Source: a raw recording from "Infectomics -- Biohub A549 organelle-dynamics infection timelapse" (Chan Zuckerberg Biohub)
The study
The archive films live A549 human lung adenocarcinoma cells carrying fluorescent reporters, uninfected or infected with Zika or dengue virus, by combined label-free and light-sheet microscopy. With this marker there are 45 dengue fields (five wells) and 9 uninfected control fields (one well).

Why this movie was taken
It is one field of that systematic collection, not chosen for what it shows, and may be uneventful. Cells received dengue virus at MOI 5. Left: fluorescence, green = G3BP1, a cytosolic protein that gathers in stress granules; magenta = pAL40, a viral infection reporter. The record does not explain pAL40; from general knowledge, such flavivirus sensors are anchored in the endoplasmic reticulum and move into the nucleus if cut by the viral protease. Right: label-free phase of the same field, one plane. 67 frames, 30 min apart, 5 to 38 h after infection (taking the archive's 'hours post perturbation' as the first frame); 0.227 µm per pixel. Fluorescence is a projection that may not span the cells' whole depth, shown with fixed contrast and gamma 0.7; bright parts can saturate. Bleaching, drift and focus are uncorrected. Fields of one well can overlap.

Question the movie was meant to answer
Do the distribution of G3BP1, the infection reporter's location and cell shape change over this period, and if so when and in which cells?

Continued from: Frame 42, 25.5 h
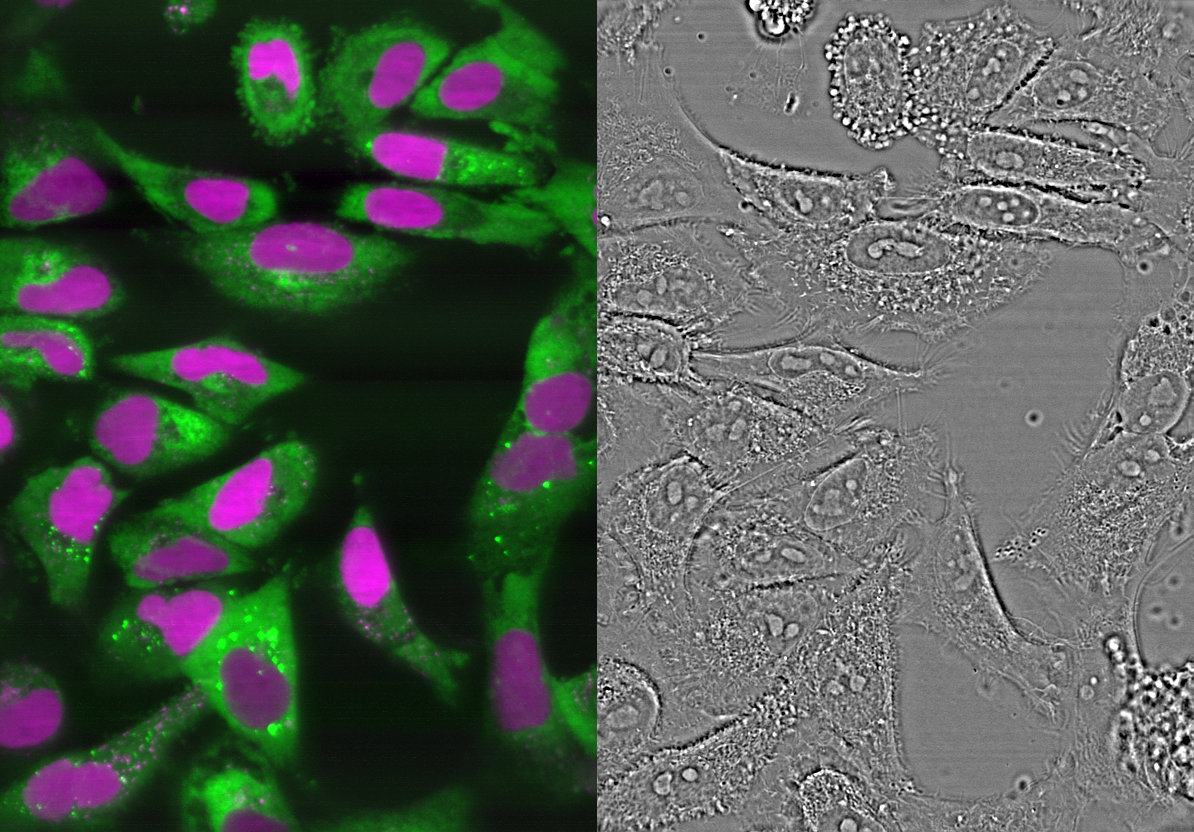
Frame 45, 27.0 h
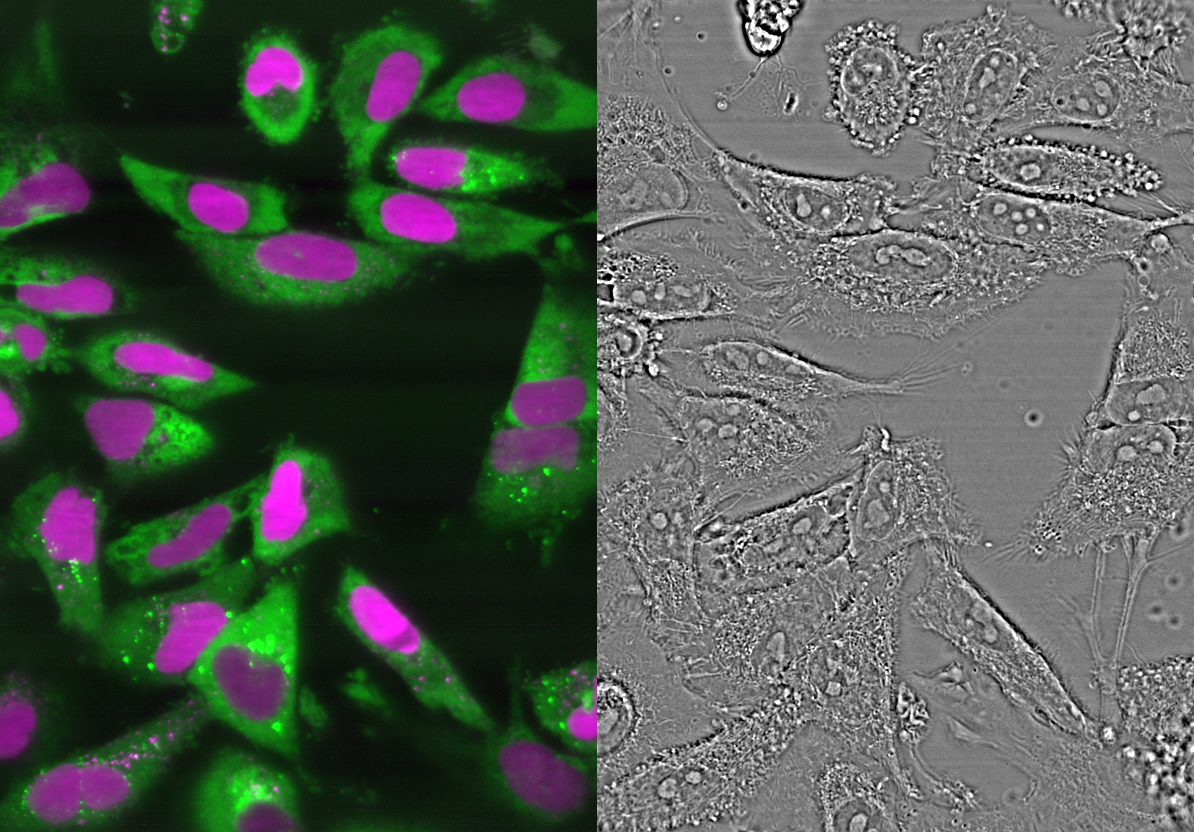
Vacuole-like compartments now seem to open in the cytoplasm of the dim-nucleus cell beside the bright-nucleus migrating cell. Its G3BP1 was fairly even at 26 h, but by 26.5 to 27 h it lies in a lacy network around rounded, G3BP1-excluding spaces, while the nucleus narrows. Swollen ER or endosomes are possible; neither channel identifies the membrane. Similar holes appear beside the nucleus in the older meshwork cell, so its pattern probably reflects cytosol displaced by organelles, rather than merely thicker cytoplasm as I had allowed.

The left-edge cell shrinks further, its pAL40-filled nucleus compact by 26.5 h and G3BP1-positive blebs around it, making a second death likely, though the field edge cuts it off. The elongated upper cell keeps its G3BP1 spots for 1.5 h, so they now count as plausible condensates, and blebs as it narrows. The triangular cell's bodies last about 11.5 h. Condensation, vacuolation and blebbing thus occur in different cells, as asynchronous stress would produce; no new mitotic rounding is visible.

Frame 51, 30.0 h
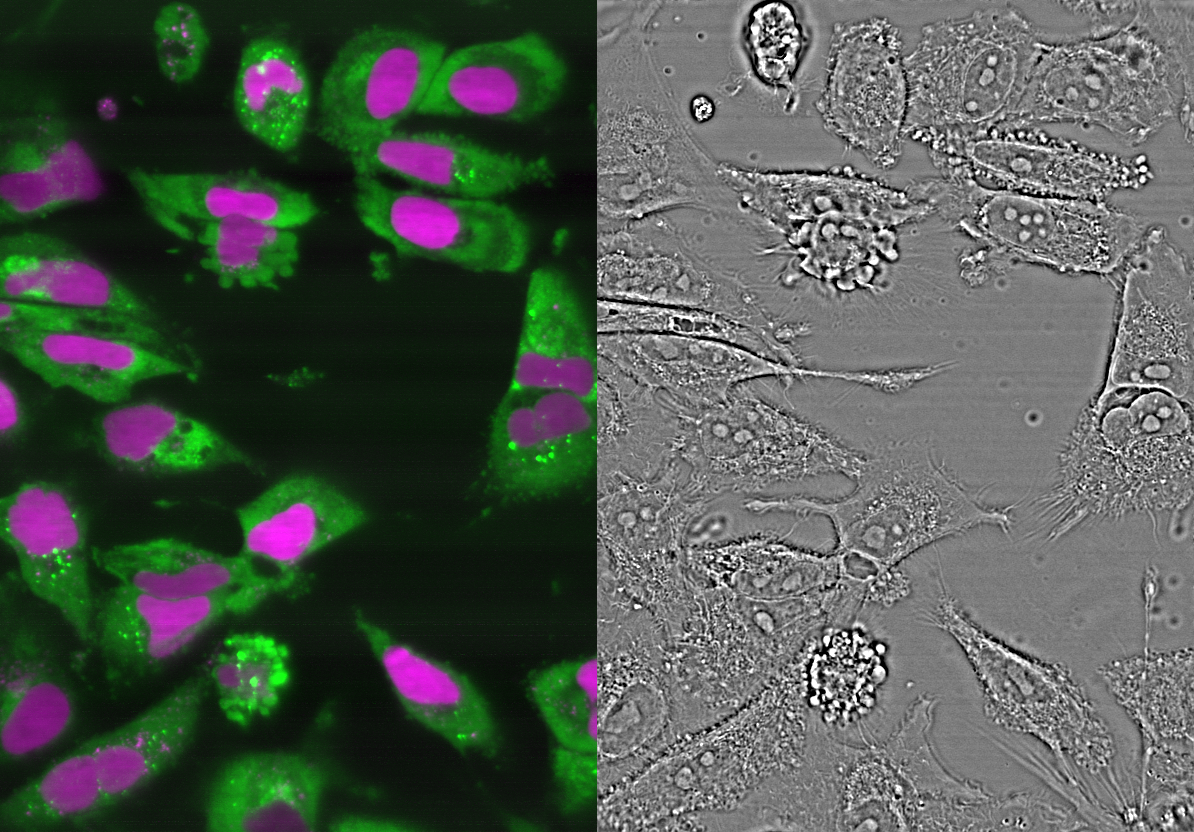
Two cells collapse together between 29.5 and 30 h. The triangular cell, after carrying G3BP1 bodies for about 14 h, shrinks abruptly into a ball of G3BP1-bright blebs around a small, weak pAL40 nucleus, which suggests apoptosis. The broad central cell, where fine G3BP1 dots gathered from about 27.5 h, becomes large blebs on retraction fibres with its nucleus still filled; this resembles the first death, but its fate is open. Since that first death had no obvious granules, condensation may accompany fatal stress without being required.

Contraction can still reverse. The vacuolated cell rounds and blebs at 28 h, then respreads. The left-edge cell also re-expands from 27.5 h and extends a process, so I was wrong to call its death likely.

Separate round holes sharpen in the meshwork cell's cytoplasm, supporting swollen organelles. The crescent-nucleus cell, long blebbing, now accumulates G3BP1 foci from about 28.5 h, while the elongated upper cell's foci diminish.

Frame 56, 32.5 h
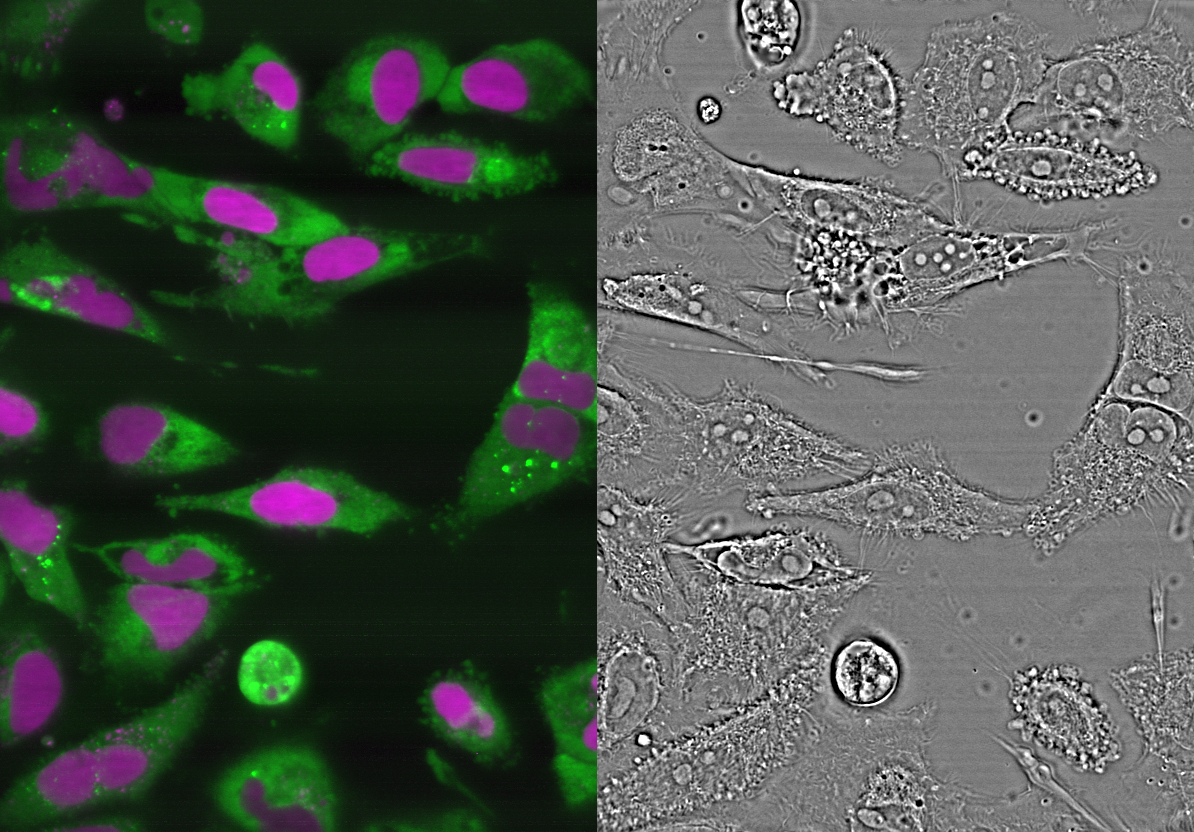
The broad central cell's collapse is now a clear apoptosis. Within half an hour its pAL40-filled nucleus breaks into small bodies and its G3BP1 dims, probably through leakage or degradation. The bright-nucleus cell to its right crawls over and by 32 h spreads against the remains. It could be engulfing them, but overlap would look the same.

The triangular cell dies differently. Its bleb cluster stays rich in G3BP1, with a clear bubble swelling beside it, then by 32.5 h rounds into a smooth sphere. This suggests late osmotic swelling, yet retained G3BP1 argues that the membrane has not fully ruptured.

The spindle-shaped lower cell contracts and blebs from 30.5 h, its nucleus becoming compact and folded. A third collapse may be starting, but other cells have recovered from this.

G3BP1 condensation remains partly reversible: foci appear around the bright nucleus of the migrating cell at 31 to 31.5 h and mostly vanish by 32.5 h, while the crescent-nucleus cell loses many foci and respreads. In the lower cell bordering the gap, foci become fewer and coarser, possibly by fusion.

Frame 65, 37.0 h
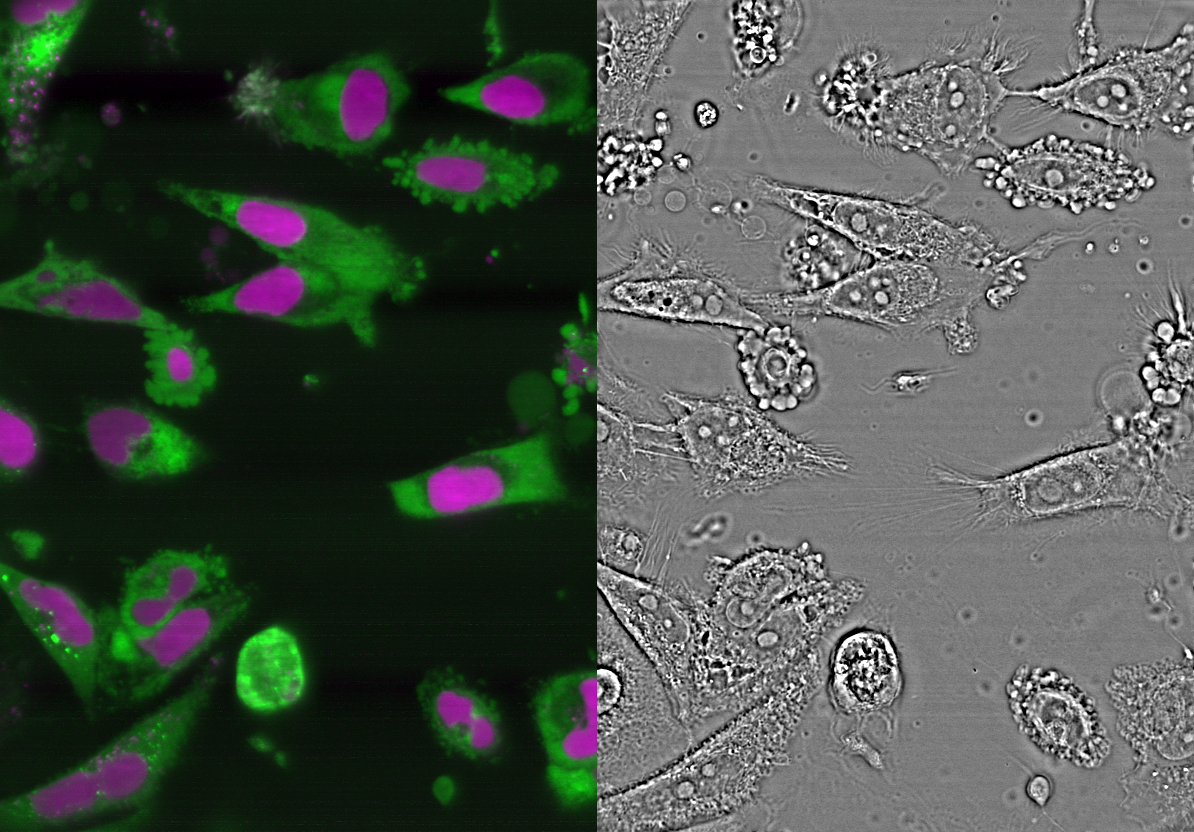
Death now spreads through the field, as dengue-induced apoptosis would explain; uninfected control fields show no such bursting over this period. By 34 h, a large upper-left cell and the blebbing crescent-nucleus cell have burst into blebs, the latter with its pAL40 nucleus broken up. A bottom cell fragments by 35 h, and the pair bordering the gap gives way to bleb clusters at 36 h, where at least one has died. A pale G3BP1-containing bubble there suggests late swelling. Several victims had only moderate nuclear pAL40, while the brightest nuclei mostly survive, so sensor signal does not predict death. G3BP1 foci preceded some collapses, not all: the lower cell of the pair carried them for about 11 h before it died, yet the left-hand cell has kept its cluster even longer and is still spread.

Vacuolation is reversible: G3BP1-excluding spaces enlarge in two cells, then largely close in one by 35 to 36 h and the other by 37 h.

A bright-nucleus cell crawls toward the pair's vacated space with smooth G3BP1. Another cell contracts into blebs by 37 h, nucleus compact but unbroken. The folded-nucleus lower cell still has not collapsed.

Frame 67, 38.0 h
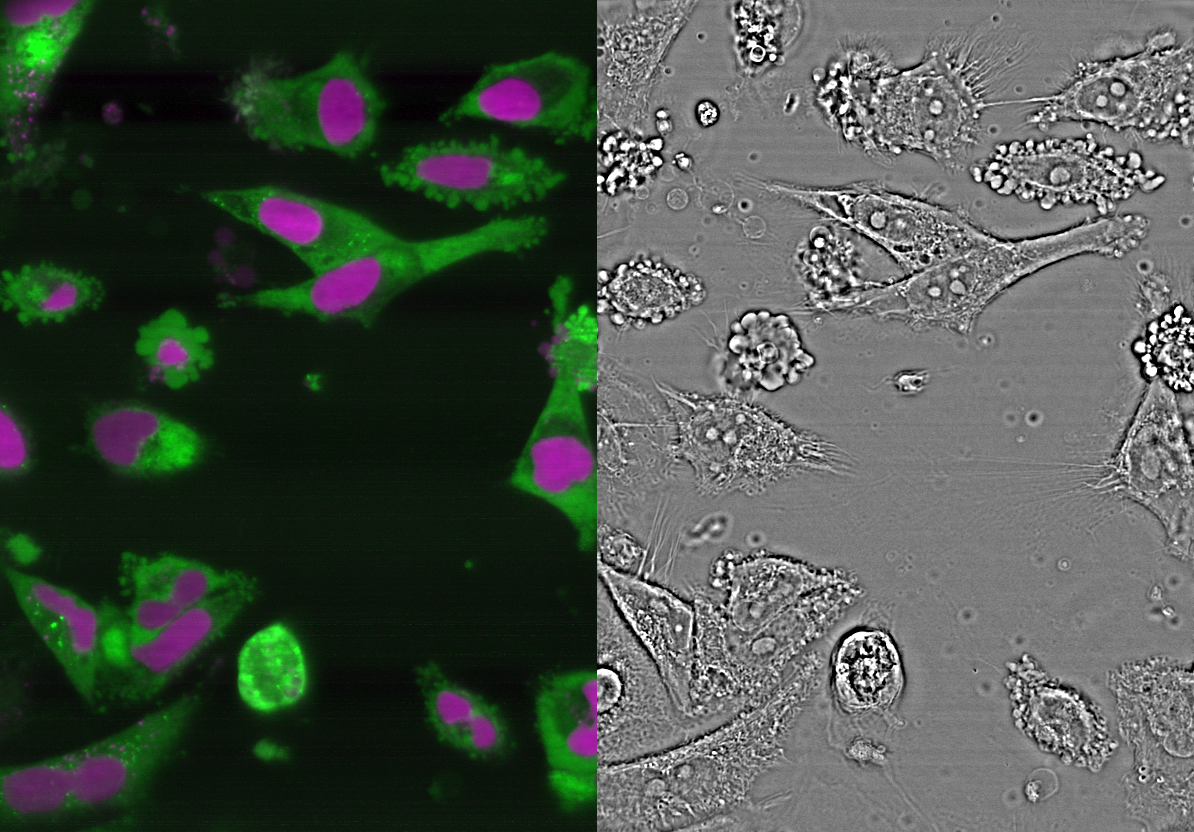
Death reaches another cell while sensor-positive neighbours stay active. The elongated left-hand cell, with a spread nucleus at 37 h, retracts by 37.5 h. The blebbing cell beside it cannot be followed separately in that frame, but by 38 h two bleb-covered bodies with small, compact nuclei remain. Apoptosis is likely for both, though neither nucleus has clearly fragmented. G3BP1 formed no obvious foci in the elongated cell at 37 h.

The migrating bright-nucleus cell turns and reaches the dead pair's remains; contact does not prove engulfment. The pale bubble there vanishes by 37.5 h, through rupture or detachment. One central cell extends a long process, while its neighbour gains fine G3BP1 dots at 38 h, too late to test persistence. The cell lower at the left still holds the G3BP1 cluster it has carried for about 14 h and remains spread.

Over the film, nuclear pAL40 rises from about 8 h, durable G3BP1 foci start around 15.5 h in few cells, and death appears from 22 h. Neither reporter alone predicts which cells die. Uninfected control fields show dim nuclei, diffuse G3BP1 and no such deaths, which ties all three changes to infection, though not to a particular viral protein.

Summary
Dengue must translate and cleave its polyprotein on ER membranes. An ER-anchored sensor cut by the viral protease would release a fragment into nuclei, while stalled translation can condense G3BP1 with mRNA into stress granules. At 5 h these A549 cells are spread, with perinuclear pAL40 puncta, dim nuclei and diffuse G3BP1. From about 8 h pAL40 rises in nuclei cell by cell, including cells that had not divided, and by 14.5 h most nuclei are filled. In uninfected control fields nuclei stay dim to 38 h. Cells keep dividing until about 20.5 h, the last clear division I noted. Their daughters usually refill nuclei within an hour, probably by importing an existing soluble pool.

G3BP1 foci appear at 15.5 h in the triangular lower cell and the one beneath, then in more cells around 25 h; most stay diffuse. The first death comes at 22 h, more follow from 30 h, and by 38 h blebbed bodies and gaps replace much of the cell layer, though several sensor-filled cells remain spread or migrating.

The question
Largely answered. All three features change, asynchronously. Nuclear pAL40 rises from about 8 h in nearly all cells (compare 5 and 14.5 h), the median nuclear signal growing roughly 2.5-fold by 12.5 h. One upper cell stays dark until it divides around 18 h, and its daughters fill slowly, matching many neighbours by 25 h. G3BP1 changes in a minority: foci last about 14 h in the triangular cell (20 and 25.5 h) and in a left-hand cell (about 24 to 38 h), about 11 h in a cell bordering the gap, and are brief or variable elsewhere. Shape changes include mitotic rounding (20 h), reversible blebbing and, from 22 h, apoptosis-like collapse (30 to 38 h). Neither nuclear pAL40 nor G3BP1 foci alone predict death.

Three uninfected fields show divisions and reversible blebbing, but no nuclear filling, clear G3BP1 foci or bursting cells, while fields from two other dengue wells show all three. Infection is therefore the likely cause. The controls come from one well and may overlap, and viral antigen and the sensor design are missing, so protease cleavage remains an inference. A related ER-anchored sensor behaved alike, entering nuclei from about 8 h after dengue infection and not in mock-infected cells [PMC9640912].

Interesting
1. Cells with strong nuclear pAL40 still divide and their daughters refill quickly, whereas the dark-nucleus cell's daughters take about 6 h. Control daughters stay dark, so mitosis alone does not load nuclei. Infection may permit mitosis and pass on cut sensor, with the slow pair infected late. Confidence is high for the divisions, moderate for the interpretation. Test with a protease-dead or uncleavable sensor, viral antigen staining and lineage tracking.

2. G3BP1 foci last about 14 h in two cells with opposite fates: the triangular cell dies as a G3BP1-rich sphere, still present at 38 h, while the left-hand cell remains spread with its cluster. Dengue-infected Huh7 cells were reported to form few or no stress granules [PMC5225315], so such durable foci could be unusual stress granules or reporter aggregates. Confidence is high for persistence, low for mechanism. Test with poly(A) RNA and eIF3 staining, cycloheximide, PKR knockout, and caspase and membrane-integrity dyes.

3. Some cells bleb or form G3BP1-excluding vacuoles, then respread or close them. Uninfected cells also bleb and recover, so blebbing is not specific to infection; similar large vacuoles did not stand out in the controls. Swollen ER or endosomes are possible. Confidence is high for reversibility, low for membrane identity. Test with ER and endosome markers, and with ROCK inhibition.

